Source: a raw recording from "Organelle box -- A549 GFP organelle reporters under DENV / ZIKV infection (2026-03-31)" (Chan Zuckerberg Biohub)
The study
Live human A549 lung adenocarcinoma cells, each well carrying one GFP-tagged organelle marker, are imaged in 3D every 6 h on a spinning-disk confocal in two uninfected wells, one Dengue-virus well and one Zika-virus well.

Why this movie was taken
It is one of 9 fields from the Zika well (D1) with this marker, part of a systematic collection across markers and conditions; it was not chosen for what it shows. Left: GFP-tagged SEC61B, marking endoplasmic reticulum. Right: label-free phase, one plane, reconstructed from brightfield. There are 4 frames, at 0, 6, 12 and 18 h after the first; filming began a few hours after virus was added, and the dose is not given. Scale is 0.352 µm per pixel. GFP is a maximum projection that may not span the whole cell depth, reduced in size and shown at gamma 0.7 with fixed contrast; the brightest parts can saturate. Bleaching, drift and focus are uncorrected. No channel reports which cells are infected, and cells can move, divide or detach unseen between frames. Fields of one well may overlap and are not independent replicates.

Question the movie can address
Do the distribution and brightness of the ER marker, and the cells' shape and number, change over 18 h in the Zika-virus well, and how does this compare with uninfected and Dengue-virus wells?

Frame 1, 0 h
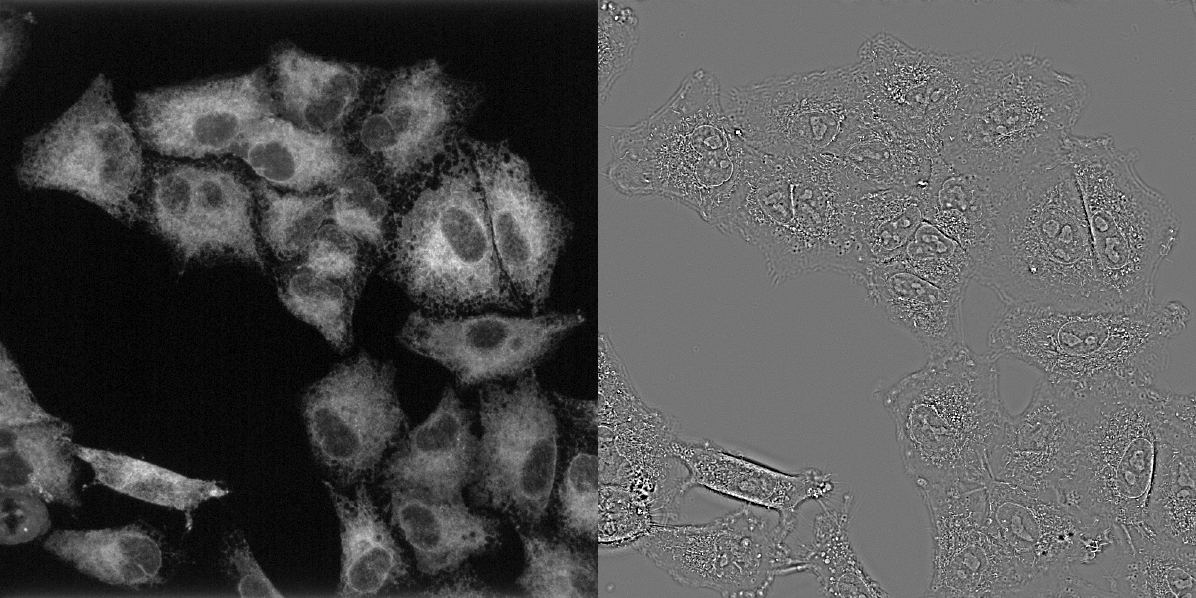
These A549 lung carcinoma cells fold and insert secretory and membrane proteins at the ER, a single continuous membrane system that includes the nuclear envelope. SEC61B is a subunit of the translocon, the channel that admits nascent proteins, so its GFP tag traces ER membrane. Zika virus depends on this organelle: in other work, its RNA is translated there into a polyprotein, and viral proteins bend ER membrane into replication vesicles, often gathering them beside the nucleus. The experiment asks whether that takeover becomes visible as redistributed marker, or as rounding and loss of cells.

At this point, a few hours after virus was added, most cells are flat, spread and attached in loose islands, and their ER looks largely ordinary. SEC61B outlines nuclei, is dense around them, and thins outward into a lacy network, clearest in the large adjoining pair. The gaps there are probably spaces between tubules, or other organelles excluding ER. Several small cells hold more marker on one side of the nucleus, which is normal asymmetry here, since cells in the uninfected wells show it too. One narrow, bright cell with strong phase edges is probably thicker or partly retracted. The population is proliferating: a rounded cell at the lower left edge appears to be in mitosis, its ER pushed aside by irregular chromosome-like shapes with no smooth nuclear envelope around them. Rounding alone is therefore not a sign of damage. Nothing here identifies infected cells, so this frame is a reference rather than an uninfected baseline.

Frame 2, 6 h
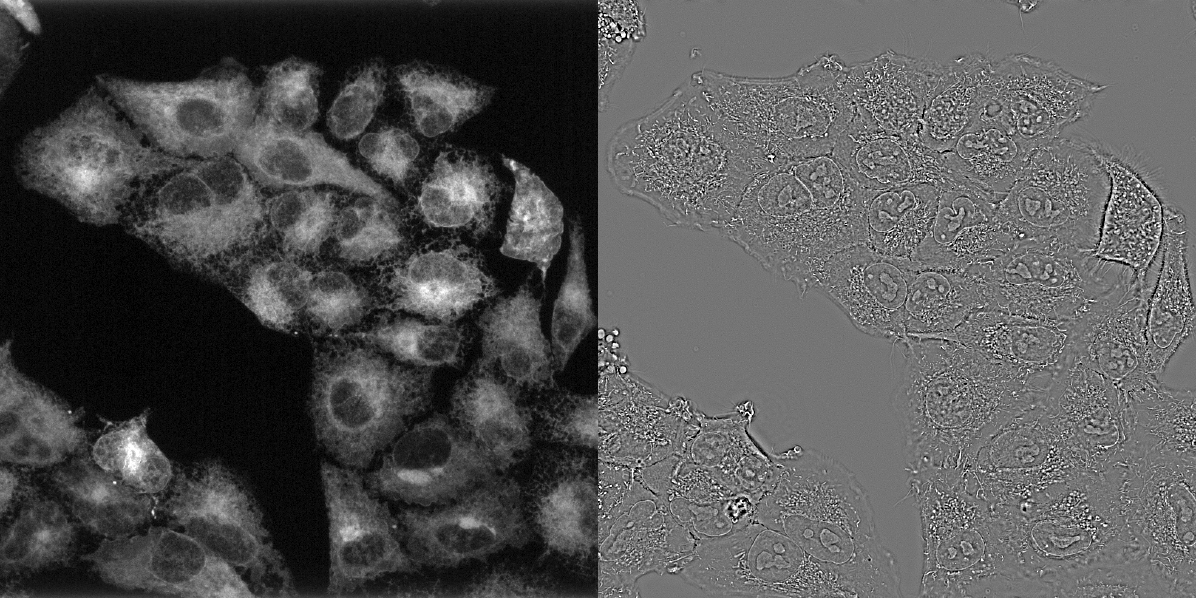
In several cells, ER membrane is now concentrated on one side of the nucleus, and in a few it has become compact. SEC61B forms dense patches there, some beside indented nuclei, while the outer ER remains a sparse, open network. Three cells of the lower island have especially compact, bright patches against the nucleus. Broad one-sided ER in the hollow of an indented nucleus also occurs in the uninfected wells, so it says little; the compact patches are the new feature. Patches well above the surrounding ER covered almost none of the cell area at 0 h and now cover about 0.9%, against 0.2 to 0.4% in three uninfected fields and 1.3 to 1.7% in one Dengue and another Zika field at this time.

In other work, Zika factories gather beside the nucleus from about 12 h after exposure in Vero cells (PMC5915449) and rise steeply from 16 h in HeLa cells (PMC10754076), so early infection is a reasonable guess. However, SEC61B shows membrane rather than virus, and crowding can thicken the perinuclear region.

The cells have not been lost overall: nuclei have risen from roughly 27 to 33, and the islands are denser, through division, migration or both. The large adjoining pair is no longer recognisable, and six-hour gaps prevent reliable tracing of most cells. One bright cell at the island edge has a contracted outline, thin trailing fibres and uneven ER, suggesting retraction, whether from stress, movement or preparation for division. Most neighbours remain flat and attached.

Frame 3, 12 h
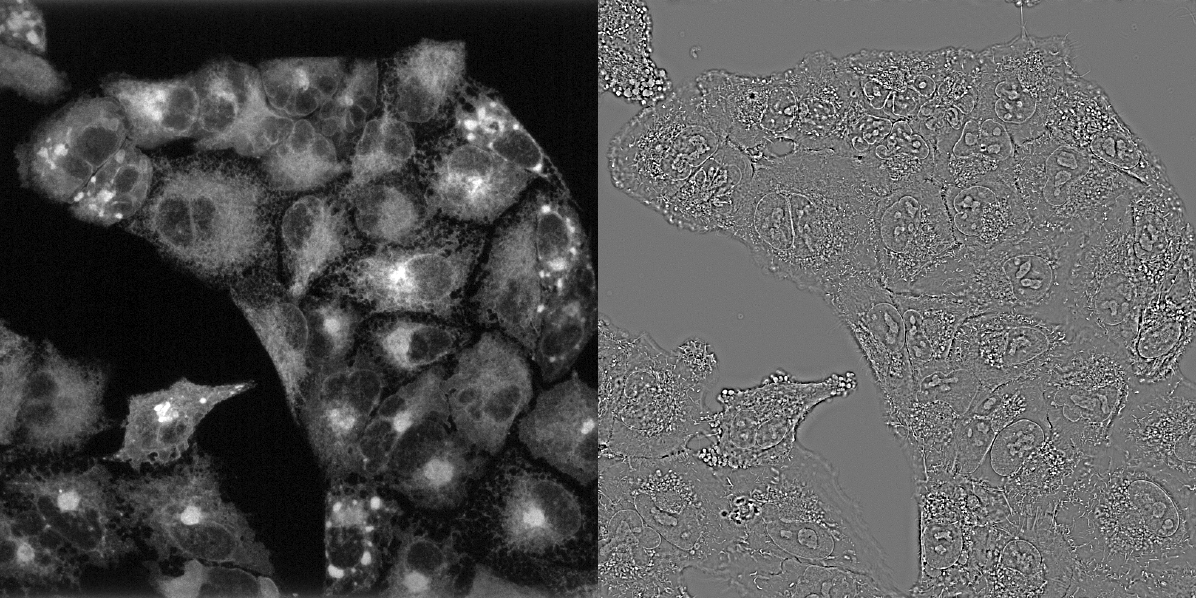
ER membrane has condensed in many cells, strengthening the earlier suspicion of viral remodelling. SEC61B now forms compact, bright bodies beside nuclei across the lower island, several of them pressed into a nuclear indentation, while the surrounding network is comparatively dim. Other cells, at the right edge, the left tip and the bottom, instead hold several rounded clumps scattered around the nucleus, a pattern not evident at 6 h. Condensed ER now covers about 2.6% of the cell area, three times the share at 6 h.

Three uninfected fields carrying the same tag keep broad, lacy perinuclear ER at this time (0.3% or less), so stacking driven by the tagged protein alone, known for some overexpressed ER proteins (PMC8430881), is an unlikely explanation. A Dengue field has similar juxtanuclear bodies, so they are not peculiar to Zika. In other work, Zika gathers SEC61B-rich ER into a dense region near the nucleus that overlaps viral double-stranded RNA (PMC7708840), so these are probably replication-associated compartments. In HeLa cells small scattered ER clusters come first and merge beside the nucleus (PMC10754076); here compact juxtanuclear patches were visible first, so the scattered clumps may be a different response. Neighbours with an ordinary lacy ER would fit uneven infection.

A few upper cells have nuclear envelopes split into several lobes, as do cells in the uninfected wells, so this is a trait of the line rather than a viral effect. Most cells remain flat and attached, including most of those with clumped ER, so reorganisation precedes any widespread rounding. The exception is a clump-bearing cell cut off by the upper left corner, which is granular and densely blebbed along its margin and is probably failing already.

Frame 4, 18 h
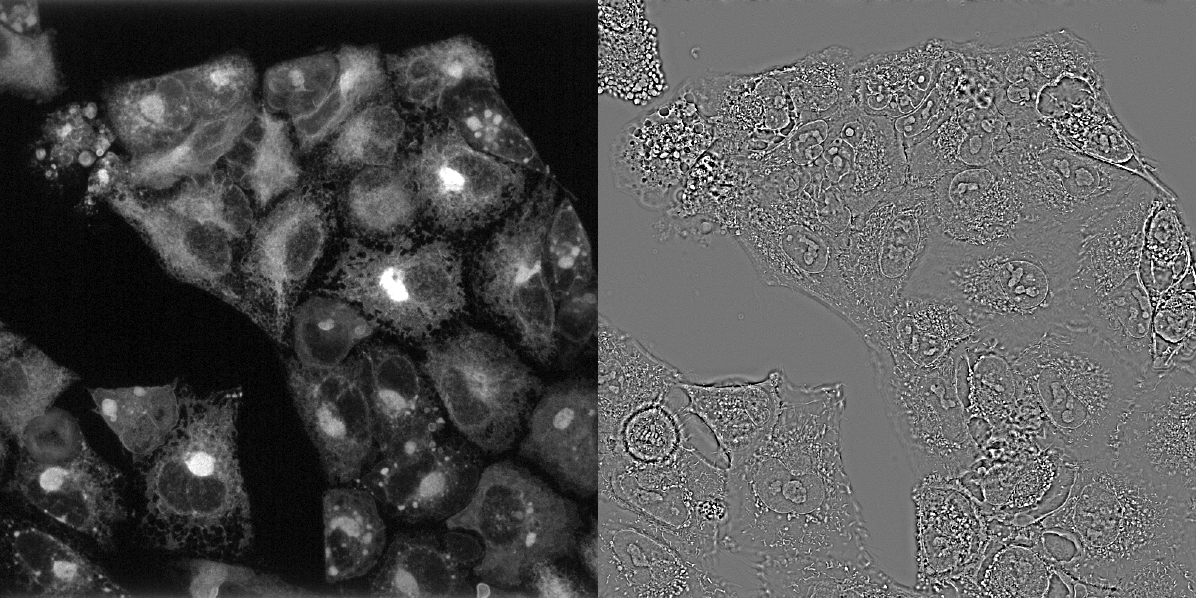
ER membrane has condensed further in some cells, and others are now failing. Many juxtanuclear SEC61B bodies are rounder and more sharply bounded, and the two brightest saturate, while the ER around them thins to an open network. Those two cells have kept nearly the same place since 6 h: their brightest core grew about two- to fourfold since 12 h, to roughly 50 to 65 µm², while the typical ER signal in the rest of the cell fell by about 15%. This fits continued gathering of membrane into probable viral replication compartments. Uninfected fields with the same tag still lack such bodies, which argues against stacking by the tagged protein, while the Dengue field shares them. A few smaller cells have bodies within a smooth, almost featureless haze, so their network has probably collapsed, or thicker cytoplasm blurs it.

At the left tip, where two cells held scattered clumps at 12 h, SEC61B now lies in separate vesicles within a blebbed, granular mass, which strongly suggests death. Clump-bearing cells along the right edge have also retracted, one trailing a thin strand, and several in the lower island now have thick, sharp phase edges with gaps opening between them. Scattered clumps may therefore mark stressed or dying cells rather than an earlier replication stage. Cell-covered area has slipped slightly since 12 h, whereas uninfected fields keep filling in.

Most neighbours stay flat, several with lacy ER. The rounded cell at lower left is most likely in mitosis: its ER encircles an irregular central gap with no nuclear envelope, and chromosome-like bars lie there in phase. Some cells in this well are therefore still dividing.

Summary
A549 cells use the ER, a continuous membrane system, to make secretory and membrane proteins; in other work, Zika reshapes it into replication compartments. At 0 h, SEC61B outlined the nuclei and spread into lacy outer ER, with mild asymmetry in some cells, as in uninfected wells. By 6 h, the islands held more cells, and a few cells had compact ER patches beside the nucleus. By 12 h, many cells had compact juxtanuclear bodies, while others had scattered rounded clumps, and one clump-bearing cell at the upper left corner was already blebbed. By 18 h, the bodies were slightly fewer but often larger, rounder and brighter, with a sparse network around them. The left tip, where clump-bearing cells had been, was now a blebbed mass of separate vesicles, strongly suggesting death, and clump-bearing cells at the right edge and in the lower island had retracted. Most neighbours remained flat and attached, some kept ordinary ER, and one was probably in mitosis. Progressive viral remodelling is the likely explanation, because uninfected cells with the same tag do not form these bodies; but no signal identifies virus or infected cells.

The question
With the comparison fields, the question is largely answered for these few fields. ER distribution clearly changes: strongly condensed SEC61B rises from almost none of the cell area at 0 h to 0.9, 2.6 and 3.0% at 6, 12 and 18 h. A second Zika field goes from 0.05 to 4.0%. Three uninfected fields, from two wells, stay at or below about 0.7% throughout, and most of that comes from a few very bright or rounded cells in one field. One Dengue field reaches 3.8% with similar juxtanuclear bodies, though scattered clumps and failing cells are rarer there, so the bodies are shared by both viruses and the scattered clumps look more typical of Zika. Brightness rises locally in the bodies, but saturation and projection prevent any conclusion about total marker. Cell number rises between 0 and 6 h, with no large loss later; division and migration cannot be separated. Cell-covered area grows from 50 to 64% of the field by 12 h and then slips to 61%, with the same plateau in the second Zika field, whereas uninfected and Dengue fields keep filling to 73 to 86%. Most cells keep their flat shape; retraction and local death become evident mainly at 18 h. With one well per virus and fields that may overlap, attribution to infection is well supported but not proven cell by cell.

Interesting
1. Several ER bodies sit in nuclear indentations (12 and 18 h). Indented nuclei with broad ER in the hollow also occur in uninfected wells, so the bodies probably form where ER is already dense rather than denting the nucleus themselves. Whether the centrosome sets the place is a guess; in HeLa cells, movement of Zika compartments toward the nucleus did not need microtubules (PMC10754076). Stain centrosomes, viral double-stranded RNA and NS3 in infected and uninfected cells, and test microtubule loss in A549.

2. Scattered clumps and compact bodies may have different fates. The left-tip region progressed from clumps at 12 h to dead material at 18 h, and clump-bearing cells elsewhere retracted, but the sample is small and six-hour gaps weaken tracing. In HeLa cells scattered clusters come before the juxtanuclear compartment (PMC10754076), whereas here they were seen after the first juxtanuclear patches. Image every 10–15 minutes with death and viral reporters; electron microscopy could tell dilated ER from stacked membrane.

3. The outer ER has wide gaps around some bright bodies at 18 h, and in two cells that held their place the rest of the ER dimmed as the body grew, suggesting that membrane is drawn inward, although spreading, bleaching or vacuoles could contribute. Confidence is moderate at best. Measure unsaturated SEC61B in full volumes alongside a second ER membrane marker and a luminal marker, and photobleach to test whether body and network remain connected.

